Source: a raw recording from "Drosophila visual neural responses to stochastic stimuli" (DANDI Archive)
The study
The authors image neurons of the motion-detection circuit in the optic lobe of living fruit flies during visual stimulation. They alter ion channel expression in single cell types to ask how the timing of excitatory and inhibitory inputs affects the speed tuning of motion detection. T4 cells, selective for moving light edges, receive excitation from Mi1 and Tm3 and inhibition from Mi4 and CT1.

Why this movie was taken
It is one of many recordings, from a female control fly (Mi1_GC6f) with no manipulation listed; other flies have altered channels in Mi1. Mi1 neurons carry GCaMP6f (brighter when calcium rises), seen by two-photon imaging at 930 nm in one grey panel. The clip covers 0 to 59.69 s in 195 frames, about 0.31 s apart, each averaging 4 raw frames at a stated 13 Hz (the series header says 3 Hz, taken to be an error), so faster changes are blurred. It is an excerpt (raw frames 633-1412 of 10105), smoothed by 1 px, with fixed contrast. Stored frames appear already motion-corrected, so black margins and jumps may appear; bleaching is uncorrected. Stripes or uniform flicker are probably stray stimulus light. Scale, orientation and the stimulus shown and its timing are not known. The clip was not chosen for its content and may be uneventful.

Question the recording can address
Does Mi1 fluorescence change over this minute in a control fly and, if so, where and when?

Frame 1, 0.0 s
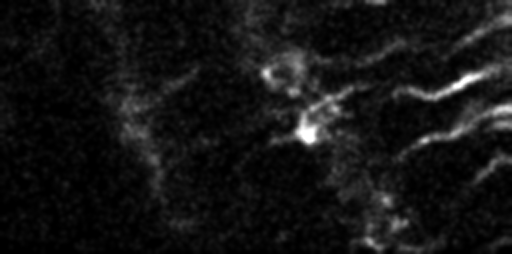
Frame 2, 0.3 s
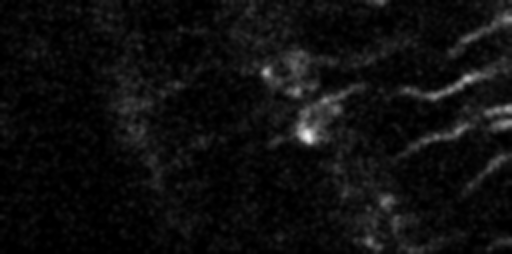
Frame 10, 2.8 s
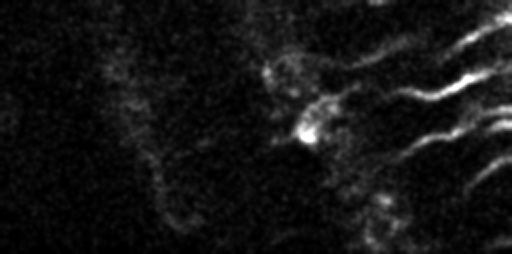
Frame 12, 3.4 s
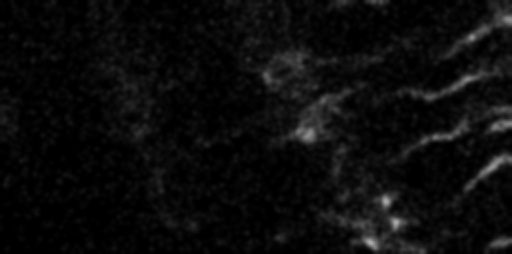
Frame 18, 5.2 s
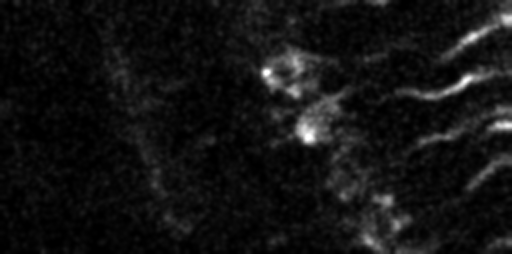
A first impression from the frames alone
The fainter arbor band may brighten about every 10 s, a rhythm the summary said was not dominant here. Seen in the sampled frames: the band is relatively strong near 0, 10.2, 20.3-22.2, 30.5, 40-41, 50.5 and 59.7 s, and weak near 5-7, 15-17, 27, 36-37, 44-48 and 54-57 s. The notes recorded several of these as isolated events and compared them mainly with the middle neurite, whose faster fluctuations could hide a slow cycle. Established: Mi1 has arbors in several layers and follows luminance. Inference: the band could carry a slow periodic input or a slow intrinsic or network rhythm, matching the roughly 10 s co-fluctuation mentioned for another control recording. Periodic movement in depth is an equally serious explanation. Only about six cycles are present, the peaks differ in size, and they were picked by eye.

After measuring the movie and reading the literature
The 10-second rhythm is probably the stimulus timetable
The faint band of fly neuron branches really does brighten about every 10 seconds, but five of six recordings show the same period, matching a 5-seconds-on, 5-seconds-off change in light that probably leaks from the visual display, so it is most likely a response to the stimulus schedule and not an internal rhythm.

What could not be tested comes first: there is no stimulus log, no recording in darkness, only 60 s per session, and the source paper could not be opened. The cause below is therefore inferred from timing.

Mi1 neurons relay brightness increases to the fly's motion detectors. In this control fly the faint arbor band does brighten about every 10 s. Its best period is 10.00 s, all six cycles crest at nearly the same phase, and five of the six are clear in amplitude, the 20 s one being weak. The period survives removal of the large 30 s event; background-subtracted fluorescence changes about two-fold. The band is not special: a ring-like arbor and an incoming axon carry the same period in roughly opposite phase, and several other structures do not carry it.

The likely cause is visible in the recordings. In the darkest pixels, light that the record regards as probable stray stimulus light switches every 5 s between broad flickering bands and fine stripes, in six of six movies, as a step and not a smooth beat. Counted from the start of each recording, it begins at 1.3-1.9 s modulo 10 in the three recordings of one length and at 5.5-6.0 s in the three of the other (chance p~0.0001, grouping chosen afterwards). That looks like a programmed timetable.

Mi1 fluorescence has the same period in five of six movies, from four flies, two of them with altered channels. The sixth has the clearest stray light but no 10 s cycle in its neurites, so stray light alone does not make the signal. The direct locking test is mixed: fluorescence follows the stray-light index better than every wrong-period square wave in three of five movies and only equals the best of them in two, and whole-field lags cluster at p=0.08 because structures differ in sign.

Lateral motion has almost no 10 s component and axon sharpness is unrelated, though motion terms do share a quarter of the band's variance. Depth movement was not measured directly. Averaging, contrast and smoothing cannot easily create opposite phases in neurites of one field.

The reader's 'slow periodic input' is supported; the 'intrinsic or network rhythm' is not, at about 4%. Opposite signs among neighbouring structures, clear in two of five responsive movies, are the only mildly new point. Surround effects of the kind studied for Mi1 in PMC10256145 or local luminance could explain them; neither was tested. The result is real but ordinary, and mainly useful for recovering the missing stimulus timing.

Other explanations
1. Intrinsic or network 0.1 Hz rhythm: about 4%. For: phases differ between columns; whole-field lags cluster only at p=0.08. Against: same 10.0 s period in 5 of 5 responsive movies from four flies, including two manipulated genotypes, equal to the period of a separate optical marker.
2. Motion or focus: about 3% as main cause. For: motion terms explain 25% of bandU variance and lower its 10 s r2 from 0.46 to 0.29 (18 regressors, so some loss is expected); band sharpness correlates with brightness at -0.81 and carries the cycle (r2 0.48), though it is normalised by brightness, so signal-to-noise could drive it (inference). Against: shifts have 10 s r2 of 0.007-0.076, axon sharpness is unrelated (r -0.07, 10 s r2 0.015), crest phase survives regression (0.6 to 0.7 s), and the same registration recovered an imposed shift. Axial movement was not measured directly.
3. Stray light adding to the band: <1%. Its 10 s mean change is about 2% of a background near 0.0156 and not significant, against a two-fold band change; rec_15983367 has strong stray light and 0 of 226 responding tiles.
4. Processing. Averaging 4 raw frames cannot turn slow calcium into a 10 s cycle; a fast display flicker could alias, but that would have to produce two-fold changes of opposite phase in neurites only. The square-wave alternation of texture argues against a smooth beat. Fixed contrast, gamma (inverted here) and 1 px smoothing cannot add a period. The 60 s excerpt holds only six cycles and limits the precision. Stored motion correction could add shared jumps, covered under 2. Together about 1%.
5. Chance peaks picked by eye: <1%.

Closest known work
PMC10256145 (passages opened; contrast normalization in Drosophila visual interneurons, 2023) is the nearest paper opened. Same: Mi1 with GCaMP6f; a dynamic surround changes Mi1 responses. Differs: 1 s local steps at mapped receptive fields, no 10 s epoch cycle, no opposite-sign structures. Left as new: only the opposite sign of neighbouring structures across an epoch switch, with unknown cause.
PMC10103069 (abstract only; retinal muscles in Drosophila): possible source of self-generated changes, no 10 s match.
PMC13211874 (abstract only; C2/C3 feedback inhibition): inhibition that could shape responses; no match.
PMC9474608 (source paper): could not be opened.

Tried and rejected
Repeated frozen-noise sequence: harmonics mostly only the fundamental; not supported, not excluded. Retinotopic travelling wave: ring1 (6.5 s) to ring2 (9.1 s) steps forward, but mid3 and ring4 phases are unreliable (R 0.44, 0.33), so rejected. Band always antiphase: rejected. Band-specific rhythm: rejected. The in-phase/opposite split in a check uses a fixed cut at 2.6 s, so the medians within groups are partly set by it; the uncut lag histograms in a check replace them. First registration run failed on a software argument and was redone. The full raw trace was not available.

